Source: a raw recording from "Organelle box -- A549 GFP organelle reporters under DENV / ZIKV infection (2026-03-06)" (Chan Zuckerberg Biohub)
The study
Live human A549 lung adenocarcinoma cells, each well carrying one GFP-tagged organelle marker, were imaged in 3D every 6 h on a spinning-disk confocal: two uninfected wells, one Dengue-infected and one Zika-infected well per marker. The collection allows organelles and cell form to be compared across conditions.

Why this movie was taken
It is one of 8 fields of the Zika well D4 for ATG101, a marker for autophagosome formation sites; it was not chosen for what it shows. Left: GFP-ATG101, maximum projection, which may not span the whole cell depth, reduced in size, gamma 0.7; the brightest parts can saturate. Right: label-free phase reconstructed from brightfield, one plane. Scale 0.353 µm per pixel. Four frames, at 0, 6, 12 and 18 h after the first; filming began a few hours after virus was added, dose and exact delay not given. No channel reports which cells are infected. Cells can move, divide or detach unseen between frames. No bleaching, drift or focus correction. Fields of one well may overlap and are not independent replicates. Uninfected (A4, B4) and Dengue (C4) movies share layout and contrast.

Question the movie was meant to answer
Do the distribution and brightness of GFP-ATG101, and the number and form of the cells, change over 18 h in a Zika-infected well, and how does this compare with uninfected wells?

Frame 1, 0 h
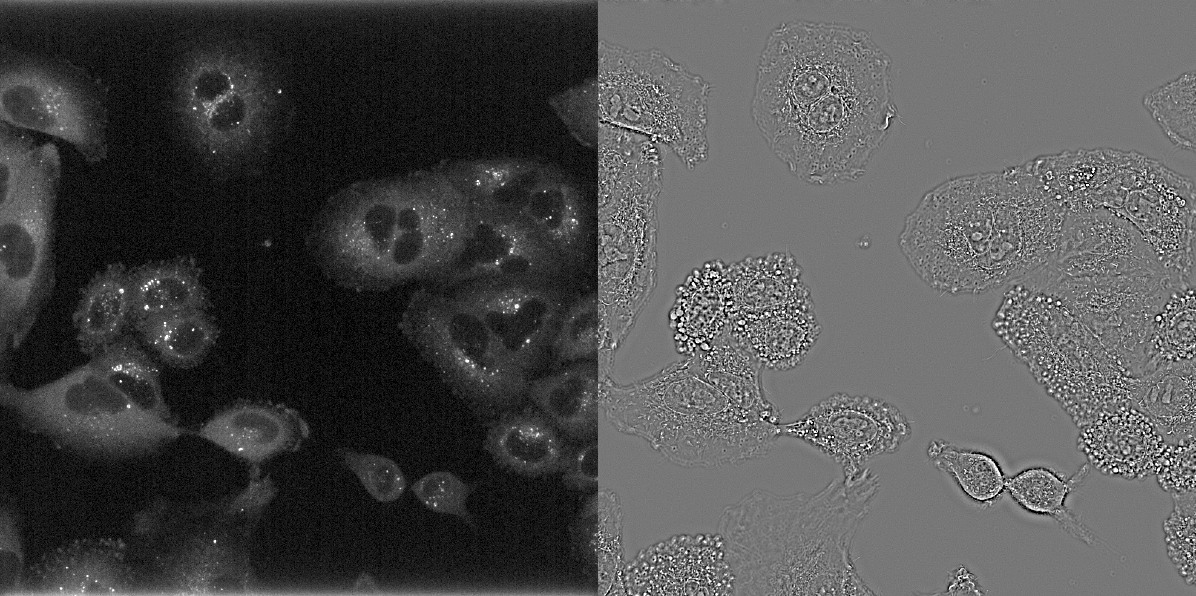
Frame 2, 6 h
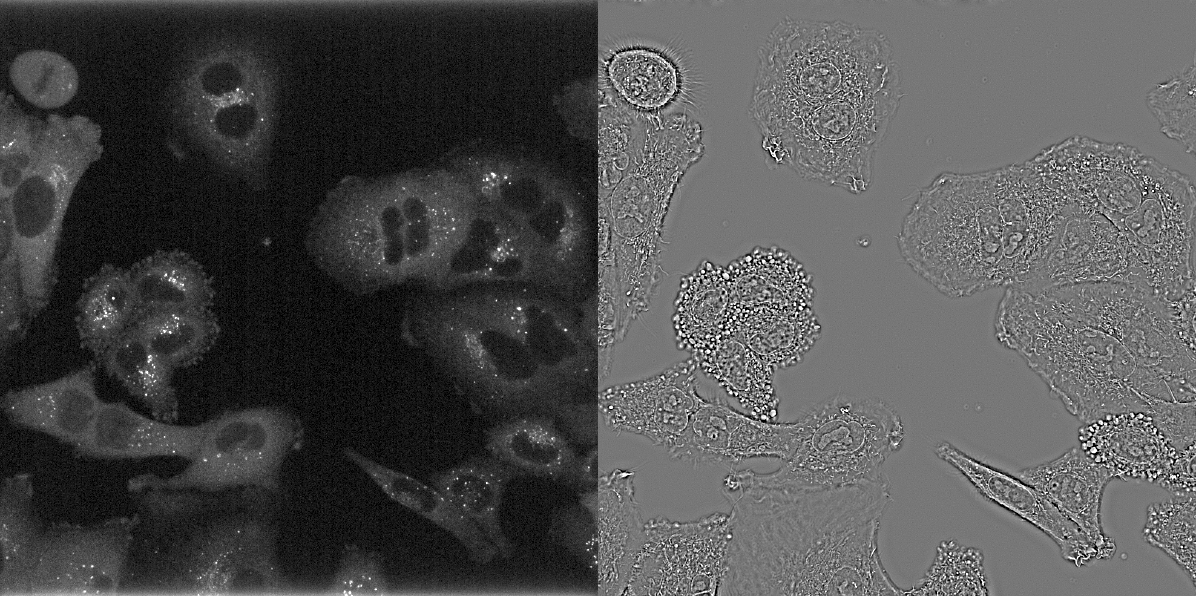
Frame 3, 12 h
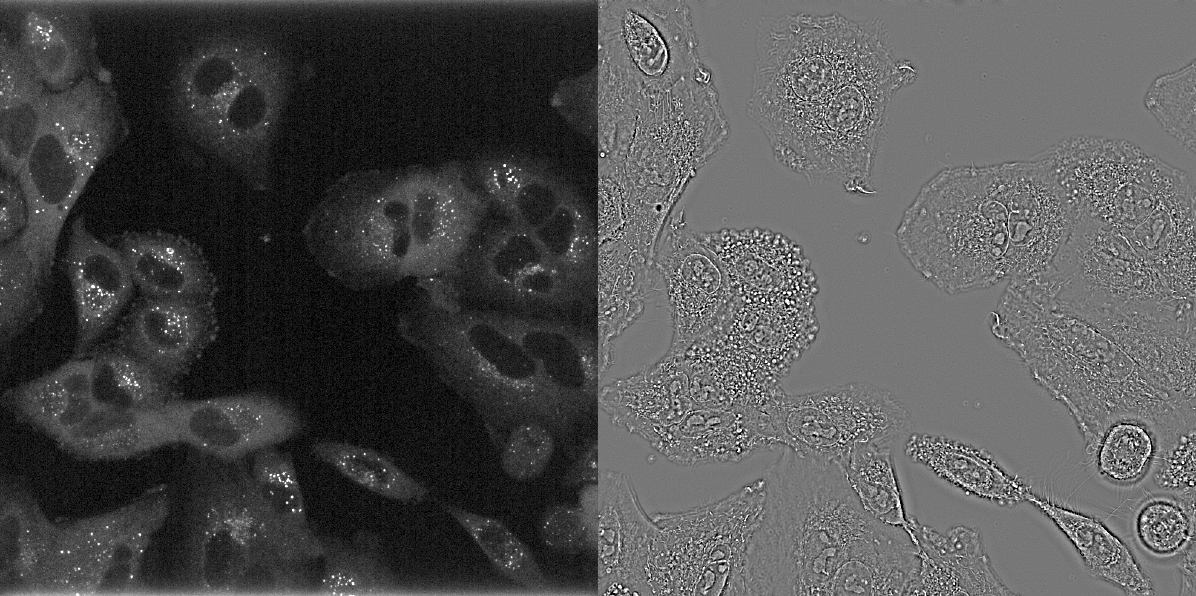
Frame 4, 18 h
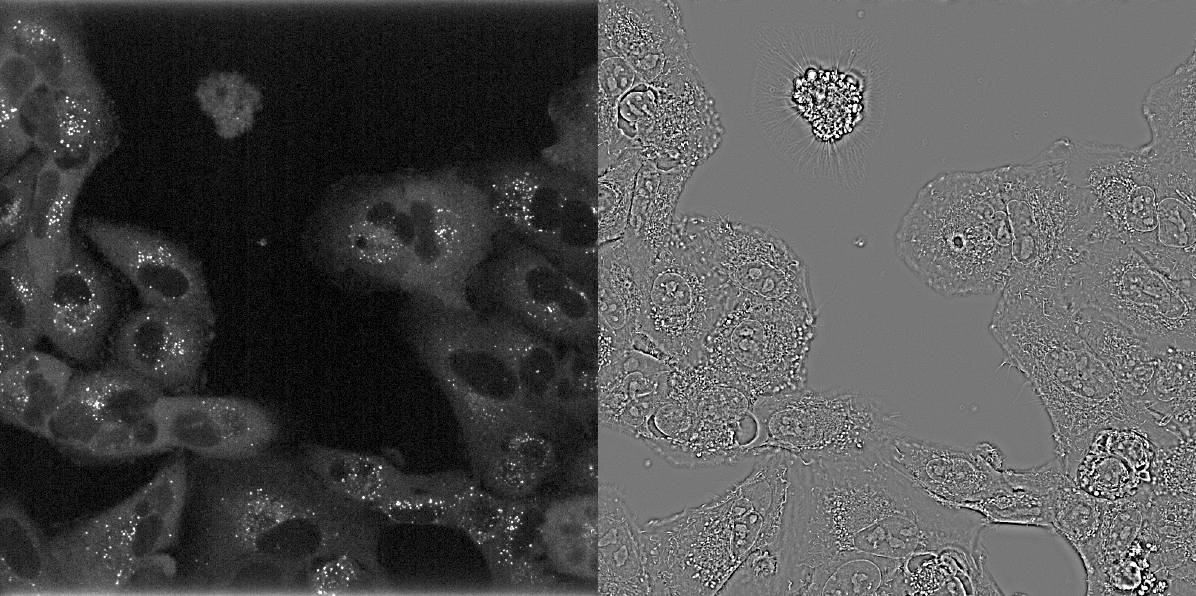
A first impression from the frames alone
ATG101 shifts into bright puncta after 6 h while its cytosolic haze stays flat. Seen and measured in the earlier notes: bright puncta go from about 4 per 1,000 µm² of cell (0 and 6 h) to nearly 7 (12 h) and about 9 (18 h). All detectable puncta rise only slightly, so existing sites or bodies mainly brighten or enlarge. Two other fields of this Zika well rise 1.6- to 2-fold, one of them overlapping this field, while three uninfected fields change 1.0- to 1.2-fold. Known: in fed cells ATG101 is mostly dispersed with the ULK1-FIP200 complex and gathers briefly at phagophore sites; Zika NS4A/NS4B can induce autophagy in other cells. Inference: more initiation, stalled sites that live longer, aggregation, or brighter lysosome-like bodies would all fit. The gain in brightness rather than number suggests stalled or enlarged sites as much as more starts. A small stationary speck outside the cells looks similar in all frames, which argues against a global imaging gain.

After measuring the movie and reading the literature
Autophagy start-site spots increase in virus-treated wells
In human lung cells, bright dots of a protein that marks where the cell starts building its recycling sacs became about 1.3 to 1.6 times denser over 18 hours in all four fields examined from one Zika and one Dengue well, and in neither of two fields from uninfected wells; whether the virus causes this is untested.

The tests that would show cause are missing: one well per virus, no infected-cell marker, no second marker and no lifetimes. What follows is a well-level association.

ATG101 belongs to the ULK1 complex, which gathers where autophagosomes begin (review). In the main Zika field, bright ATG101 puncta run 11.7, 11.9, 16.2 and 19.5 per 1,000 µm² of cell at 0, 6, 12 and 18 h, with unchanged haze; 18 h is 1.64 times the early mean (95% 1.31–2.03). Background and a stationary speck are stable. The rise survives blurring, fixed haze bins and scoring against local haze (9.8→17.1). A maximum projection could miscount if its depth shifted, but stable haze and flat uninfected fields make that unlikely.

The rise appears in 4 of 4 fields from virus wells, three Zika (two overlapping) and one Dengue, and in 0 of 2 uninfected fields from two wells. The Dengue rise is a point that the first reader did not make. Against uninfected fields the late/early ratios are 1.4–1.6 with intervals above 1; with 18 h alone, the weaker Zika field and Dengue touch 1.

The cell-level picture is less uniform than 'most cells'. With rough automatic territories, 35 of 52 Zika and 17 of 21 Dengue territories at 18 h exceed their field's early median, against 22 of 42 uninfected. Strongly punctate territories go from 3 of 56 to 17 of 73 in virus fields and from 2 of 22 to 1 of 42 in uninfected ones. Yet 18 h versus 0 h is not significant in any single Zika field (p=0.07, 0.10, 0.71), and the median in ZIKV_8 hardly moves. A coarser detector shows no rise in the main field between 0 and 18 h (1.01). The granular trio barely changes (24 to 27) and one binucleate cell is flat before it dies.

The claim that sites brighten rather than multiply is unsettled: dim peaks are nearly as common in the inverted image.

The likeliest reading (inference, about 55%) is flavivirus-associated gathering of the initiation complex; a shared inoculum or well effect is the main rival. The reading is expected from print. The nearest paper opened, PMC9667116, shows Zika activating AMPK–ULK1 and suppressing mTOR in Huh7; LC3 dots rise in Zika-infected endothelial cells and Dengue induces autophagy in A549. New is only the ATG101 time course in A549; I found none in print, and the record has no paper.

Deciding tests: replicate wells with antigen staining, inactivated-virus and untagged controls, and minute-scale ATG101 with WIPI2 or LC3.

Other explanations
1. Well, inoculum or medium-history effect in C4 and D4 rather than replication: about 20%. For: infection and well are fully confounded; both virus wells rise alike. Against: equal densities at 0 h and, in the main field, no change until after 6 h (the Dengue field is already 1.23x at 6 h, 0.94–1.66).
2. Stalled or long-lived sites, blocked flux or condensates as the sole cause, without more starts: about 15%. For: the brightest class gains most (1.9x). Against: nothing decisive; 6 h sampling gives no lifetimes.
3. Autofluorescent or GFP-holding lysosome-like bodies: about 7%. For: no untagged cells; puncta sit in perinuclear crescents; at 18 h puncta in ZIKV0 and ZIKV5 sit on slightly brighter phase (5.7 against 1.5±1.8; 5.4 against 0.8±1.9). Against: no such offset in most other frames; the phase is one plane, so the test is weak.
4. Focus, gain, gamma, projection depth or cell thickness: about 3%. A maximum projection that cut the cells differently over time could raise counts, but it should also change haze; haze, background and speck are stable, and uninfected fields with the same processing are flat. Different focus offsets per well cannot be fully excluded from projections.

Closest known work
Nearest opened: PMC9667116 (passages). Zika in Huh7 raises AMPK and ULK1 Ser-556 activity and suppresses mTOR Ser-2448 and ULK1 Ser-757. Same: the ULK1 complex is switched on. Differs: phosphorylation and lipophagy in liver cells; no ATG101/ATG13 puncta in the passages read.
PMC5977252 (passages): Zika in endothelial cells raises LC3-II and LC3 dots, with p62 loss from 12 h. Differs: downstream marker, cell type.
PMC7387654 (passages): Zika-induced autophagy by LC3/p62 blots at 24 h in Huh7; A549 used in other parts. Differs: no initiation-complex imaging in passages read.
PMC6321027 (review passages): Dengue-2 induces autophagy in A549 via IRE1α/JNK; Zika NS4A/NS4B lower Akt–mTOR in neural stem cells; the ULK complex with ATG101 moves to initiation sites when mTOR is inhibited. Together these predict this finding.
PMC8143212 (abstract only): live ATG13 puncta in starvation and mitophagy, no virus.
Left as new: time-resolved ATG101 puncta in Zika- and Dengue-treated A549 wells, not found in print.

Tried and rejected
Global gain: rejected (haze, background, speck). Focus sharpening: mean spot area falls 3.8→3.2 px, but also in uninfected movies (4.4→3.2; 3.9→3.4), and the rise survives blurring. Thickness or crowding: haze-binned and haze-relative rises persist. Zika-specificity: rejected, Dengue rises too. Counting dim sites: unusable. Registration by phase correlation: inconsistent shifts, unused. Specks in other movies: only one found, noisy (895, 1425, 913, 1445). Automatic cell territories: run, but nucleus detection is incomplete, so only supportive and statistically weak.

